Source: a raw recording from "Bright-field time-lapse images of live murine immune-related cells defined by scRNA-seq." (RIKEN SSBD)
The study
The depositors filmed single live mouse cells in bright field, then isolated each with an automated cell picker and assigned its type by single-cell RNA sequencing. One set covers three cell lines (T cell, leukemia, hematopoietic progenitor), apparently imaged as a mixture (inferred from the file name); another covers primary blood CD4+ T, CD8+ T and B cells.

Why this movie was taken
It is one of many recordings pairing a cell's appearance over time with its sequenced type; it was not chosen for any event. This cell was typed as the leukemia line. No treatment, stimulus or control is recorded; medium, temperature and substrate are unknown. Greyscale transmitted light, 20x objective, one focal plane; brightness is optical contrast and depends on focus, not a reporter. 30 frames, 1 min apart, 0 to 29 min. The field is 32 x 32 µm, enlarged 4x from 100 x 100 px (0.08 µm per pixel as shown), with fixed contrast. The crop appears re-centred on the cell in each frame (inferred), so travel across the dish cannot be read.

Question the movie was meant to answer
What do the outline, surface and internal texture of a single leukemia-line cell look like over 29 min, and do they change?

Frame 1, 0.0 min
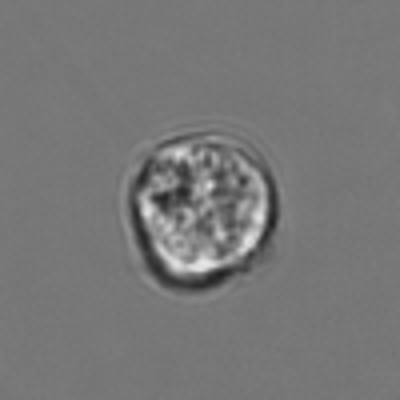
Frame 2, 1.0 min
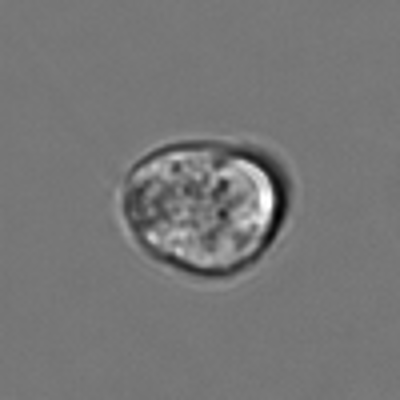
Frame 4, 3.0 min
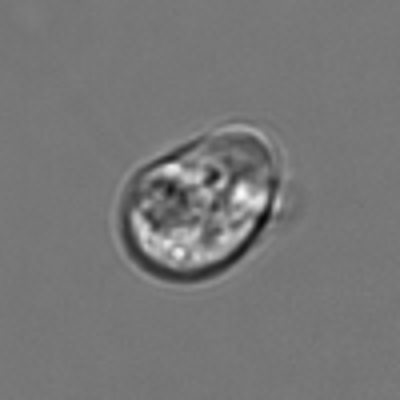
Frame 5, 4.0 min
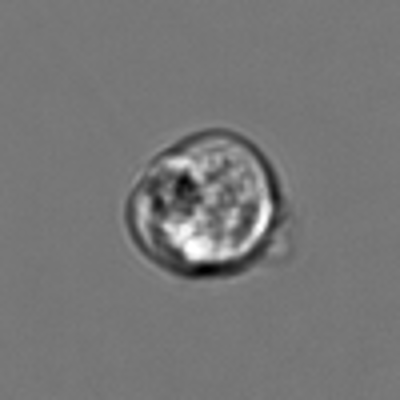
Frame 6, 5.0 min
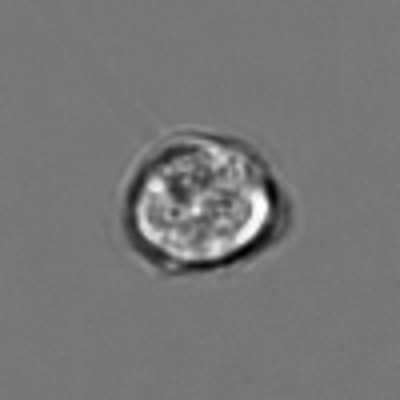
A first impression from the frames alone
The body leans and swivels over one persistent, probably tethered pole instead of tumbling freely. Seen: a dark-cored structure of similar size appears at the margin (2, 6, 10 min), inside the outline (8-9, 14-21 min) and as a profile knob (22-29 min), nearly always on or near the continuation of faint lines that keep one bearing until 26 min. Other protrusions mostly vanish within a minute. Known: lymphocyte uropods are durable, contracted rears. Inferred: a rounded suspension-type cell without recorded stimulus keeps a uropod-like pole that is moored, so apparent bulges, rings and patches are views of one structure. A gentle flow holding a moored cell could also keep the bearing constant. 11 min, with an off-line side lobe, is the clear exception.

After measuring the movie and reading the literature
Leukemia cell leans around one moored point
In one of six cells examined, a mouse leukemia cell kept one small dark spot in the same place beside a fine fixed fibre for about 26 minutes while the rest of its body leaned and swung around it through roughly 110 degrees; the spot then shifted by about 7 micrometres.

What cannot be tested comes first. There is no marker, no second focal plane and no uncropped field, so neither the molecular identity of the pole, nor its connection to the line, nor flow can be settled. The claim is for one cell; none of five other movies shows a mooring this long.

The first reader suspected that this leukemia cell leans and swivels about one moored pole. Background texture records how far each re-centred crop moved, and registering it gave exact closures. In these recovered lab coordinates the faint line, excluded from the registration, is nearly stationary: sideways SD 0.24 um against 1.78 um in the crop. A dark core is stationary too. Its blind sum over 0-26 min peaks at 46.8, against null maxima of 18.6 and 13.8, while bright features show no such fixed point. Predicting the point from the other frames, a dark blob lies within 1.6 um in 24 of 27 frames (10.2 expected), and the strongest blob does so in 18 (2.3 expected). Against this, six held-out frames do not have the point in their darkest tenth, and uncorrected strongest blobs have a larger RMS wander than the centroid through outliers.

The body swings about the point through 108 deg in the 23 frames where its bearing is well defined, but stays within 45 deg of opposite the line in 20 of 27. A taut fibre or gentle flow would both give that bias, so flow remains open as a contributor. At 27-29 min the knob moves off by up to 7 um, the line turns to 104-112 deg, and nothing dark is left behind, which argues against dirt or a scratch.

Cropping, averaging or enlargement are unlikely causes: re-centring would move a fixed object within the crop, and single held-out frames show the core. One focal plane does leave a ventral adhesion patch or organelle cluster possible.

Leukemia cell 15_32 holds its bulb for about 3 min at a time, then steps; 15_76 has a beaded line but marginal scores; the other three show no bulb with a line.

The best reading is a lasting uropod-like pole moored near the dish beside a retraction fibre or tether. T-cell uropods that transiently anchor cells in collagen are the nearest opened report; anchored, elongating rears are known in perturbed neutrophils. The record reports nothing. What is left as new is the prolonged swing about one point, in one cell.

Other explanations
1. Dirt or a scratch on the dish (about 4%). For: fixed for 26 min. Against: knob moved about 7 um with the cell, line turned 16-24 deg, nothing dark left at the old point.
2. Steady flow or drift holding a moored cell and setting the line's bearing (about 20% as a contributor; compatible with mooring). For: body within 45 deg of opposite the line in 20 of 27 frames. Against: swing of 108 deg over 23 off-centre frames with line bearing SD 1.9 deg. A taut fibre would give the same bias. Neighbours cannot be seen, so this stays open.
3. The inner dark patch is a nuclear lobe or organelle cluster and only the late knob is a uropod (about 15%). Against: patch and knob share a lab position far above the nulls. An organelle cluster inside an anchored pole fits equally well.
4. A ventral adhesion patch that became a knob late (about 15%). The centroid is at times only 1.3-2 um from the core. One focal plane cannot decide.
5. Registration, re-centring or averaging artefact (<2%). Against: exact closure, and an independently fixed line; single frames show the core by leave-one-out.

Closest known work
Nearest: PMC2276041 (opened, passages read). T-cell uropod about 3-5 um long and 3 um wide transiently anchors the cell in 3-D collagen and is then released passively. Same: size, rear anchoring, release. Differs: migrating T cells in collagen. Left as new: a leukemia-line cell with no recorded stimulus kept at one point for about 26 min while the body swings around it.
PMC3808352 (opened, passages read): filamin-A-null neutrophils fail to retract the uropod; it cites MLCK-inhibited neutrophils whose thin rear membrane stays anchored and elongates. Differs: perturbed, stimulated neutrophils.
PMC8058417 (opened, passages read): VLA-4 adhesiveness higher at the rear, LFA-1 at the front, in human T lymphocytes; a possible mechanism, untested here.
PMC3656870 (opened, passages read): membrane tethers anchored by alpha4beta1/VCAM-1, pulled from THP-1 cells by AFM.
PMC7010256 (opened, passages read): CLL cells polarize spontaneously with CD50-rich uropods; no mooring in the passages read.
PMC4620509 (opened, passages read): magnupodia and uropods of progenitors on stromal cells.
PMC7349263 (opened, passages read): ALL motility; no tethers in the passages read.
Valignat 2014, wind vane uropods: seen only in a reference list, not opened.

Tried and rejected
A first line detector without background high-pass was too weak before 21 min; replaced. The automatic strongest blob sometimes picks rim shadows, so hand-corrected positions were backed by blind and leave-one-out tests. My earlier count of 25 of 27 blobs within 1.6 um used the same frames that set the point and had no chance level; replaced by 24 of 27 held out against 10.2 expected. The 150 deg swing included frames with the body almost over the pole, where bearing is ill-defined; narrowed to 108 deg. A possible kink in the outer fibre after 26 min could not be tested: 27 min overlaps the old line only near the crossing and 28-29 min not at all. The 8-frame score cannot separate mooring from a cell that simply stays still. Whether the background texture belongs to the dish or the camera was not tested; if it is camera-fixed the results hold provided the stage did not move between frames, which the still line supports.

